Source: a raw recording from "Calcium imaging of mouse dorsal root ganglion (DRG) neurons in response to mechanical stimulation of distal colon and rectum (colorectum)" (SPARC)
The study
The authors image whole DRGs ex vivo, still connected to the colorectum, to characterize the mechanical and chemical sensitivity of colorectal sensory neurons and where they lie in thoracolumbar and lumbosacral ganglia. VGLUT2-Cre mice crossed with Ai95D express the calcium sensor GCaMP6f (brighter when calcium rises) in VGLUT2 sensory neurons.

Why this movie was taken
It is one of many recordings of ganglia during colorectal stimulation, not chosen for what it shows. T12 ganglion, male, 25.8 weeks, saline group. Stimulus, read from the file name: probably graded distension (steps from 15 to 60 mmHg); onset times not recorded. Only a small share of a ganglion's neurons serve the colon. Widefield; 175 frames over about 35 s (timed from this mouse's other recordings), one kept in 12 of 2100, so brief events can be missed. Scale not recorded. Top: fluorescence as deposited, reduced in size. Bottom: same field, aligned, each spot's rise over its baseline relative to its surroundings (black none, white 4%), lightly smoothed in space and time. It hides field-wide changes; focus shifts, movement or drifting debris can light it up, and rings or crescents when the tissue shifts are probably dust on the optics.

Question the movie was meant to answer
Do any neurons in this ganglion change calcium during the recording, and if so which, when and for how long?

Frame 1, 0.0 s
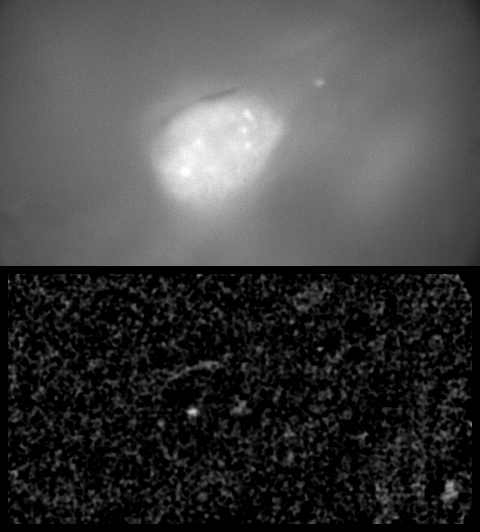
This is a T12 dorsal root ganglion, a compact cluster of sensory neuron cell bodies that stands out against dimmer surrounding tissue because its VGLUT2 neurons carry GCaMP6f. Each neuron sends one branch to the periphery and one toward the spinal cord. When distension stretches the colorectal wall, mechanically gated channels in the endings of colonic afferents depolarize them. Spikes then travel to the ganglion, and where they invade the soma, voltage-gated calcium channels open and GCaMP6f brightens. In other work, such signals rise within a fraction of a second and decay over about a second or longer. Graded pressure should separate low- from high-threshold afferents, but few T12 neurons serve the colon, so most should stay silent.

At the start the ganglion looks largely quiet. A handful of somata are bright in the raw view, but steady brightness may reflect more indicator, higher resting calcium or better focus rather than firing. In the relative-change view, one compact spot inside the ganglion, close to a moderately bright soma, lies above its baseline, with a weaker patch nearer the brighter cluster. The first may be ongoing activity or a small displacement; the faint arc along the ganglion's dark margin suggests some tissue shift. Later frames must decide.

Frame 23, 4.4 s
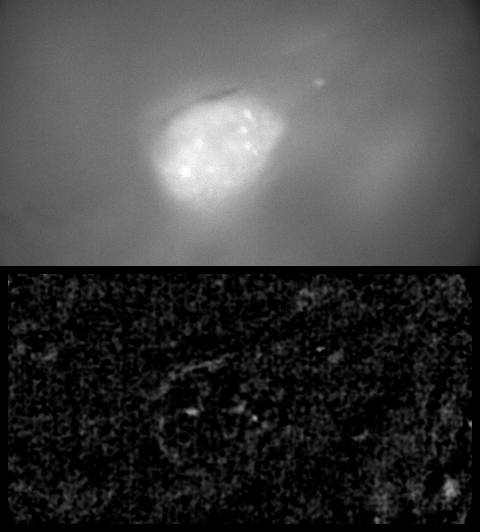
One small soma on the flank of the bright cluster is probably firing. Its GCaMP6f jumps by about 5% within roughly 0.2 s at 0.4 s, falls by half over the next 0.8 s and is lost in background by about 2.2 s. The same soma jumps again at about 3.9 s, peaks near 4.2 s and is already dimming at 4.4 s, while its close neighbour barely changes. The tissue is nearly motionless throughout, so two calcium rises about 3.5 s apart are the best reading. Each presumably reflects one or a few spikes opening calcium channels in the soma; in colorectal afferents elsewhere, GCaMP6f resolves single spikes and returns to baseline in 1 to 2 s [PMC6513768]. Whether distension or spontaneous firing drives them is unknown without onset times.

A broader, softer patch beside the uppermost bright soma brightens from about 1.4 s, peaks near 3.0 s at about 1% and is fading by 4.4 s. With the tissue still, this is probably a deeper, out-of-focus neuron whose calcium rises more slowly, perhaps with a train of spikes.

The spot flagged at the start persists without a clear rise-and-fall, so a fixed mark or slight displacement looks more likely there than firing. Most neurons stay quiet.

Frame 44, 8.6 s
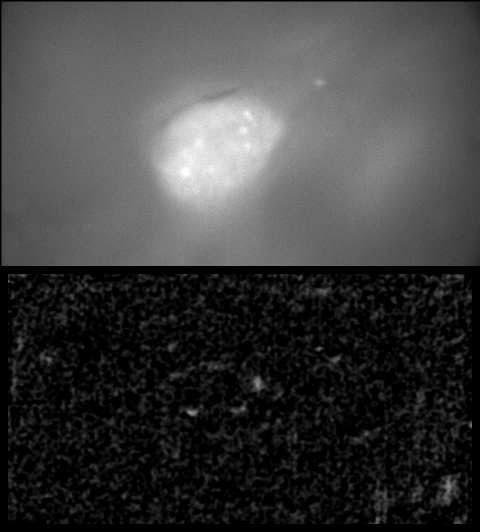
The softer neuron beside the uppermost bright soma is probably in a second, larger calcium rise. Its GCaMP6f falls only partway after the first rise, climbs again from about 4.8 s, holds roughly halfway up through 6.4 s, then climbs to its peak at about 8.2 s and is still strongly raised at 8.6 s. A rise lasting nearly 4 s fits sustained spiking whose calcium entry outruns pumps and buffers, and the soft outline fits a soma below focus.

The tissue shifts at about 6.6 s and stays displaced, while the whole field dims by about 2%. Such a sustained pull could be the gut being distended, but nothing in the recording reports pressure. Displacement may add to the later part of the soft neuron's rise; it cannot explain the part that begins beforehand, in still tissue.

The small flank soma clears its calcium after 4.4 s, reaching background by about 6.2 s, and stays dark through 8.6 s, including across the shift. Its earlier rises therefore had nothing to do with this movement.

The two spots deeper in the ganglion persist as crescents, supporting displacement over firing. No wider recruitment appears.

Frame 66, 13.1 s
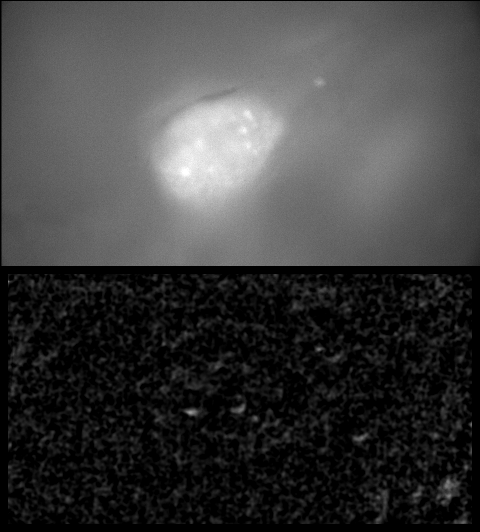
The small neuron on the flank of the bright cluster is probably firing intermittently. GCaMP6f jumps in its soma at about 9.2 s and peaks by 9.5 s, falls to about a third of that peak by 10.1 s and reaches background near 11 s. It jumps again at 12.3 s, peaks near 12.5 s and is well down but still visible at 13.1 s, when the cell can just be made out in the raw view. The fast rise and the return over about 2 s fit one or a few spikes admitting calcium that pumps and buffers then remove. With the earlier rises at 0.4 and 3.9 s, the spacing is irregular, at roughly 3 to 5 s. The 9.2 s rise comes while the displaced tissue holds still, so firing explains it better than movement; the 12.3 s rise comes as the tissue moves back toward its first position, but has the same size and time course.

The softer neuron beside the uppermost soma falls by more than half by 9.5 s and is near background by about 10.7 s, ending a rise of roughly 6 s. It stays quiet during the flank neuron's 12.3 s rise, so the two are not locked together. No other neurons join in convincingly; spontaneous firing and distension remain indistinguishable.

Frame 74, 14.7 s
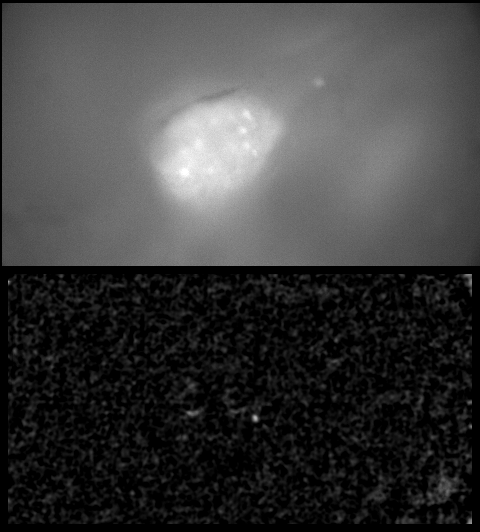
The small neuron on the flank of the bright cluster is probably firing again. GCaMP6f in its soma is still falling from the last rise through 13.9 s and nears background only at 14.3 s. It then jumps by about 5% at 14.7 s, when the cell is also clearer in the raw view while its close neighbour barely changes. A rise of about 0.2 s after a fall of nearly 2 s fits spikes opening voltage-gated calcium channels, followed by slower removal through pumps and buffers.

This onset comes about 2.4 s after the 12.3 s rise, against roughly 3 to 5 s between earlier ones. The neuron may be firing more often, as an afferent under increasing distension might, but so few irregular intervals cannot show a trend.

The tissue is displaced a second time from about 13.2 s, farther than before, and the crescents weaken as it moves. If these pulls come from the gut, this may be a stronger pressure step, about 6.6 s after the first; standard protocols in this preparation use rising 5 s steps [PMC6513768]. The soma lights about 1.5 s after the movement starts, further favouring firing over displacement. The softer neuron stays silent, and no others join convincingly.

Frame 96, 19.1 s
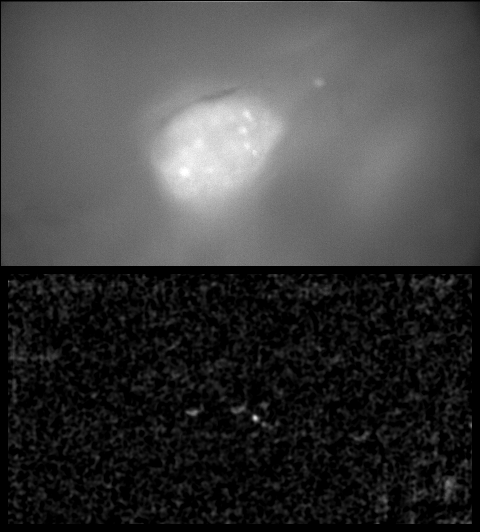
The small flank neuron probably completes one calcium rise and begins another. GCaMP6f in its soma peaks at about 14.9 s, falls by half in about 1 s and reaches background only at about 17.4 s, as pumps and buffers clear the calcium. A brief levelling between 16.3 and 16.9 s could reflect a small extra spike, though this is within what noise could produce. The soma is dark at 18.3 s, jumps at about 18.7 s and is just past its peak at 19.1 s, distinct in the raw view, while its close neighbour does not brighten.

This rise comes about 4 s after the last, so the shorter interval noted at 14.7 s was not the start of steady acceleration. Irregular, low-rate firing fits better, whether spontaneous or driven by the colon.

The tissue holds its second displaced position to about 18 s, then moves back, reshaping the deeper crescents. The soma lights roughly half a second after this release and with the same rise and size as in still tissue, which favours firing, though release of a stretched gut could be its trigger. Faint specks lie beside the soma at 19.1 s; no other neuron joins convincingly yet.

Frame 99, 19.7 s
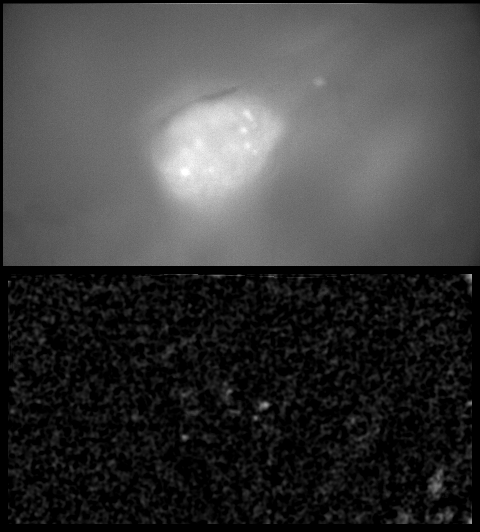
The small flank neuron is probably clearing the calcium from its latest firing. GCaMP6f in its soma falls to about half its peak by 19.7 s, and the cell also fades in the raw view. Most of this decline comes by 19.5 s, while the deeper crescents still hold their shape, so falling calcium explains it better than tissue movement. Firing was short, as before, probably because spiking stopped and pumps and buffers took over.

A second spot, next to this soma on the side toward the ganglion's margin, brightens as the first one dims. It was one of the faint specks at 19.1 s, and is clearer at 19.5 s and strongest at 19.7 s. It may be another neuron starting to fire, since its rise begins before the tissue shifts. That shift comes by 19.7 s, when the crescents fade and a spot appears over the brightest soma, so displacement could add to it. Whether it decays as a transient will decide.

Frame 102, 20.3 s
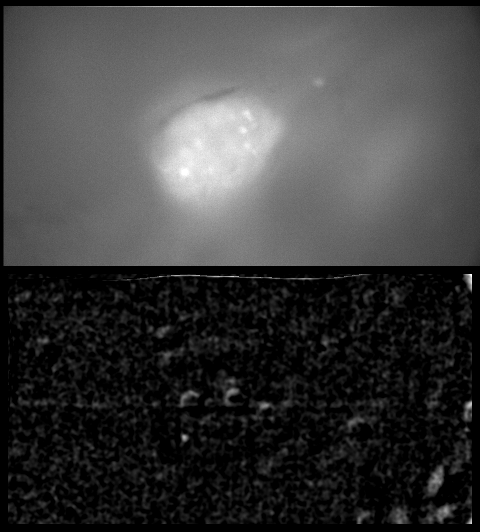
The small flank neuron is probably still returning to rest. Its GCaMP6f falls further between 19.7 and 20.3 s, to under a third of the peak, and the cell is only faint in the raw view, as expected while calcium is pumped out or buffered.

The second spot, toward the ganglion's margin, stays raised through 20.3 s but looks flatter. The tissue moves by 19.7 to 20.3 s, farther than in either earlier shift, and the spot now lies along a straight line crossing the field, probably a camera seam, so its present outline is unreliable. Its brightening began before this movement, however, so a faint second neuron remains a fair possibility.

The spot over the brightest soma persists without decaying. It strengthened with the shift, so displacement of a very bright cell is likelier than firing, though a slow calcium rise remains possible. This third and larger pull may be another pressure step; no wider recruitment appears with it.

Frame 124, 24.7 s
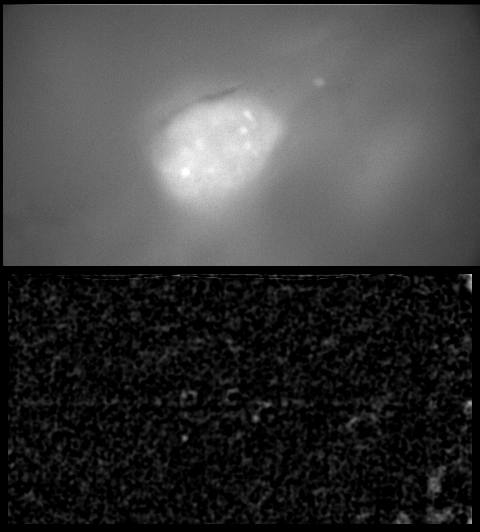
The small flank neuron is probably firing again after about 4 s. Its soma reaches background by about 21 s and stays dark through 22.9 s. GCaMP6f then jumps at about 23.1 s and peaks at 23.3 s, when the cell is also distinct in the raw view; it has dropped by more than half at 23.9 s and is only a trace by 24.5 s. The tissue holds still across this rise and most of its fall, so spikes followed by calcium clearance explain it best. The onset comes about 4.4 s after the last, continuing the slow, irregular firing.

The same soma brightens weakly at 24.7 s. This may be another firing after an unusually short gap, but the tissue moves back at the same moment and the crescents fade, so it is uncertain.

The second spot toward the margin peaks again at about 21.2 s and declines through about 23.7 s while the tissue stays nearly fixed. With its earlier start before the shift, this makes a faint second neuron likelier than displacement alone, although the seam beneath it blurs its outline. The spot on the brightest soma holds steady for seconds and dims as the tissue returns, favouring displacement. No wider recruitment appears.

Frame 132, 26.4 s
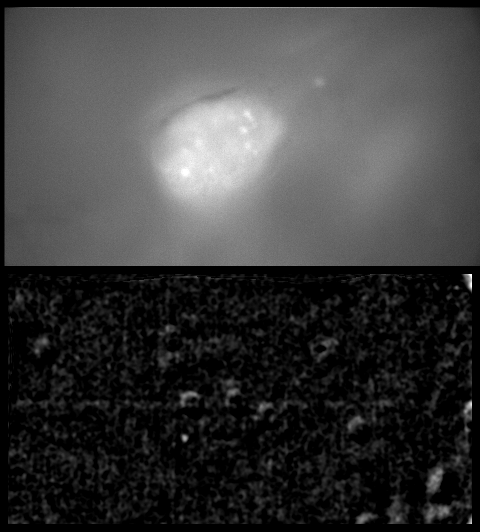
The small flank neuron probably fires once more and begins to clear its calcium. The weak signal at 24.7 s was the start of a genuine rise: GCaMP6f is bright in the soma at 24.9 s, peaks at 25.1 s with its highest level so far, and the cell stands out in the raw view. It falls to about half by 25.9 s and is still visible at 26.4 s. Part of this height comes from starting before the previous calcium was fully cleared, so the two responses add. This onset follows the 23.1 s rise by only about 1.7 s, the shortest gap so far, so the firing is irregular, but one short gap does not show a response to rising pressure. It also comes just as the tissue moves back, not as it is pulled further.

The spot on the brightest soma shrinks to about a third while the tissue is back near its earlier position, and returns at 26.1 to 26.4 s with the next displacement, together with crescents inside and well outside the ganglion. Its brightness follows position, strengthening the case for displacement there. No other neuron joins convincingly.

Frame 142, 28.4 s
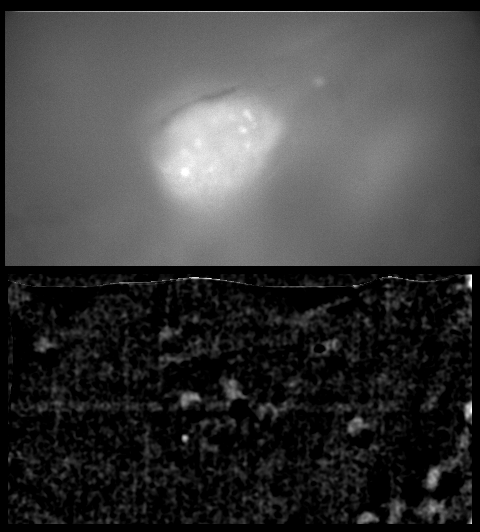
The small flank neuron clears the last of its calcium and is then probably at rest. GCaMP6f in its soma fades to background by about 27 s and shows no rise through 28.4 s, when the cell is harder to make out in the raw view. Its last rise began at about 24.8 s, so a gap of at least 3.6 s is still within the 3 to 5 s intervals seen earlier. The short gap before that rise therefore did not start sustained faster firing. Each earlier rise took about 2 s to fade, so another of that size is unlikely to have been missed.

The tissue is meanwhile pulled farther than at any earlier time, moving from about 26.1 s and settling by about 27.8 s. If the pull reflects distension, this would be the strongest step yet, and the flank neuron does not answer its onset. The patches deeper in the ganglion strengthen together with crescents outside it that gain dark partners on one side; a shared onset with paired bright and dark sides fits a tissue shift rather than several neurons firing. The spot on the brightest soma also holds steady without decaying, so displacement remains the likelier reading there. No recruitment is evident.

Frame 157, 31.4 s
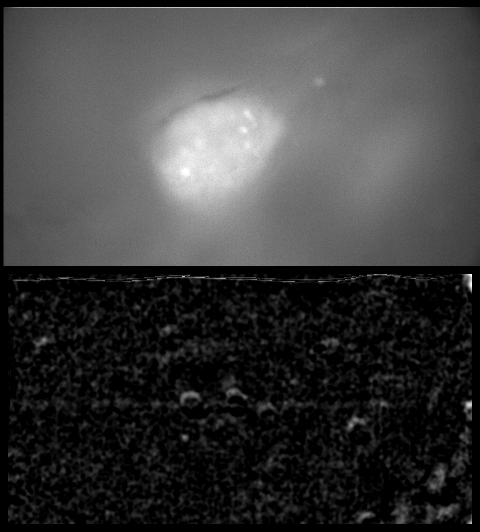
The small flank neuron probably fires again and then recovers. GCaMP6f jumps in its soma at about 28.8 s and peaks at 29.0 s, falls to less than half by 29.8 s and reaches background near 30.7 s. It shows no clear signal from then through 31.4 s. The patches inside and outside the ganglion hold their shape and place while this spot comes and goes, so spikes followed by calcium clearance explain it better than movement. The onset comes about 4 s after the last, so the cell keeps its usual slow, irregular pace even while the tissue is held at its greatest displacement. It fires only once in that time, which does not suggest drive by a strong, sustained stretch.

By 31.4 s the tissue is moving back: patches throughout the field weaken together, the deeper ones thin back to crescents, and several somata blur. The brightest soma's spot dims at that moment too, again favouring displacement over a falling calcium signal. No other neuron joins convincingly.

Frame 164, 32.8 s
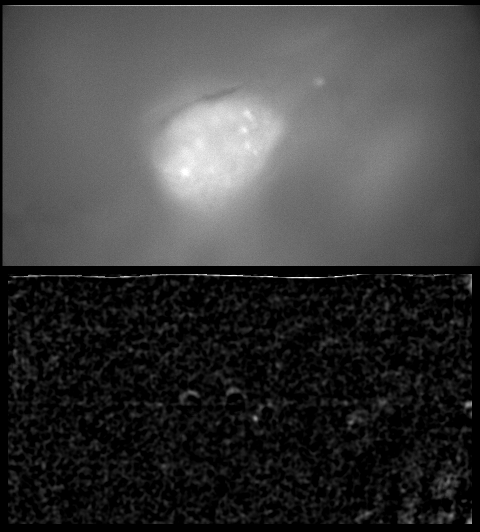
The small flank neuron probably fires another short burst and is now clearing the calcium. Its soma is dark through 31.8 s, GCaMP6f is brightest there at 32.2 s, and the signal then dims steadily to a weaker but still compact spot at 32.8 s, when the cell remains distinct in the raw view. The rise within about 0.4 s and the slower fall again fit spikes letting calcium in, followed by removal through pumps and buffers.

The tissue settles around the onset, as patches elsewhere weaken, so movement could add to the rise. The deeper crescents then hold their shape while the soma dims, which favours a real transient. The onset comes roughly 3 to 3.5 s after the last, within the cell's usual irregular range and without sustained acceleration.

The brightest soma's spot disappears during the same tissue shift, so it still looks like displacement. No other neuron convincingly joins.

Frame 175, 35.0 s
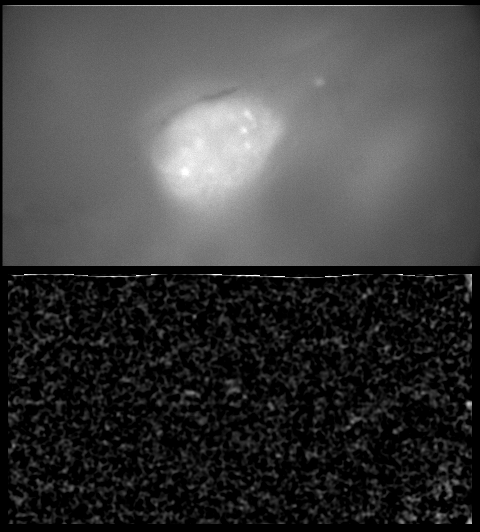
The small flank neuron finishes clearing calcium from its last firing and probably rests until the recording ends. GCaMP6f in its soma falls from a compact spot at 32.8 s to about a third of its peak by 33.2 s, fades into background around 34 s and shows no clear return through 35.0 s. The cell has also dropped out of the raw view, while its close neighbour remains visible. The tissue is nearly still through this fall, so calcium removal explains it better than movement.

Over the whole movie, this neuron made ten similar calcium rises, about 3.5 s apart on average (1.7 to 5.3 s), each falling by half in about 1 s or less and mostly gone in about 2 s. Two came before the tissue first moved, one during each of the four displacements, and the rest just after each release. A softer neuron probably rose twice before 10.7 s, and a faint one toward the margin probably rose near 18.5 to 23.7 s. No recruitment followed the growing displacements. If these are the pressure steps, slow ongoing firing is likelier than graded distension drive, although firing after each release leaves some colonic influence possible.

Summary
Sensory neurons in this T12 ganglion send one branch to the periphery and one to the spinal cord. When spikes invade the soma, voltage-gated calcium channels open and GCaMP6f brightens, then dims as pumps and buffers remove the calcium. In colonic afferents, wall stretch can start those spikes.

One small neuron on the flank of the bright cluster fired throughout. Its ten calcium rises, each about 4 to 6%, began near 0.4, 3.9, 9.2, 12.3, 14.7, 18.7, 23.1, 24.8, 28.8 and 32.0 s. Each rose within about 0.2 to 0.4 s, fell by half in about 1 s or less and was mostly gone in about 2 s, unless the next began first. Gaps ran from 1.7 to 5.3 s. In other colorectal afferents, single spikes give resolvable transients that fade in 1 to 2 s [PMC6513768], so each rise may be one or a few spikes. A softer, perhaps deeper neuron beside the uppermost soma probably rose from 1.4 to 4.5 s and from 4.8 to about 10.7 s, peaking at 8.2 s. A faint neuron between the flank cell and the margin probably rose from about 18.5 to 23.7 s. Patches deeper in the ganglion and over the brightest soma followed tissue position, so they report displacement.

The tissue was displaced four times, each time farther, at about 6.6 to 11.5, 13.2 to 18, 19.6 to 24.4 and 26.1 to 31.1 s. These fit four pressure steps: a distension recording of this ganglion at another depth shows the same staircase, the two shear recordings do not, and the published protocol uses 5 s steps at 15, 30, 45 and 60 mmHg [PMC6513768]. Pressure itself was not recorded.

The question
Yes: one neuron certainly changes calcium, repeatedly from 0.4 to about 34 s, about 2 s each time. The best evidence is the pair of rises before 6.6 s, when the tissue is still, and those at 23.1 and 28.8 s, when the displaced tissue holds still. Of the frames repeated here, 13.1, 19.7, 20.3, 26.4 and 32.8 s catch it fading, while 28.4 and 35.0 s show no clear signal. The softer neuron is probable, since its first rise and the start of its second came in still tissue; the margin neuron is less certain. If the displacements are the pressure steps, the flank neuron fired twice before any step, once in each, and not faster as steps grew. The same cell also fires irregularly in a shear-flow recording of this ganglion. Ongoing firing is therefore likelier than encoding of pressure. No neuron here showed a convincing response to the largest step. The marks that moved could hide some cells.

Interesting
1. The flank neuron keeps firing slowly across stimuli, without its neighbours. This could be intrinsic membrane instability, ectopic firing from an axon cut in dissection, or ongoing input from its peripheral ending. Confidence is high in the firing and low in its source. Lidocaine on the nerve silenced such activity in inflamed mice in other work [PMC11017743]; the same test here would separate peripheral from somatic origin.

2. After each of the four apparent releases the neuron fired within 0.4 to 0.9 s. Relaxing tissue might trigger or reset it, or this may be chance in a cell firing every 3.5 s; the other distension recording of this ganglion does not clearly repeat it. Confidence is low. Repeating one step many times with logged pressure would decide.

3. A small bright spot outside the ganglion stays visible throughout and moves with the tissue, so it is not a mark on the optics. It could be a displaced sensory neuron, as known in other work from spinal roots and nerves, or autofluorescent debris. Confidence is low, as it shows no convincing calcium rise. Neuronal immunostaining, or potassium depolarization during imaging, would distinguish them.

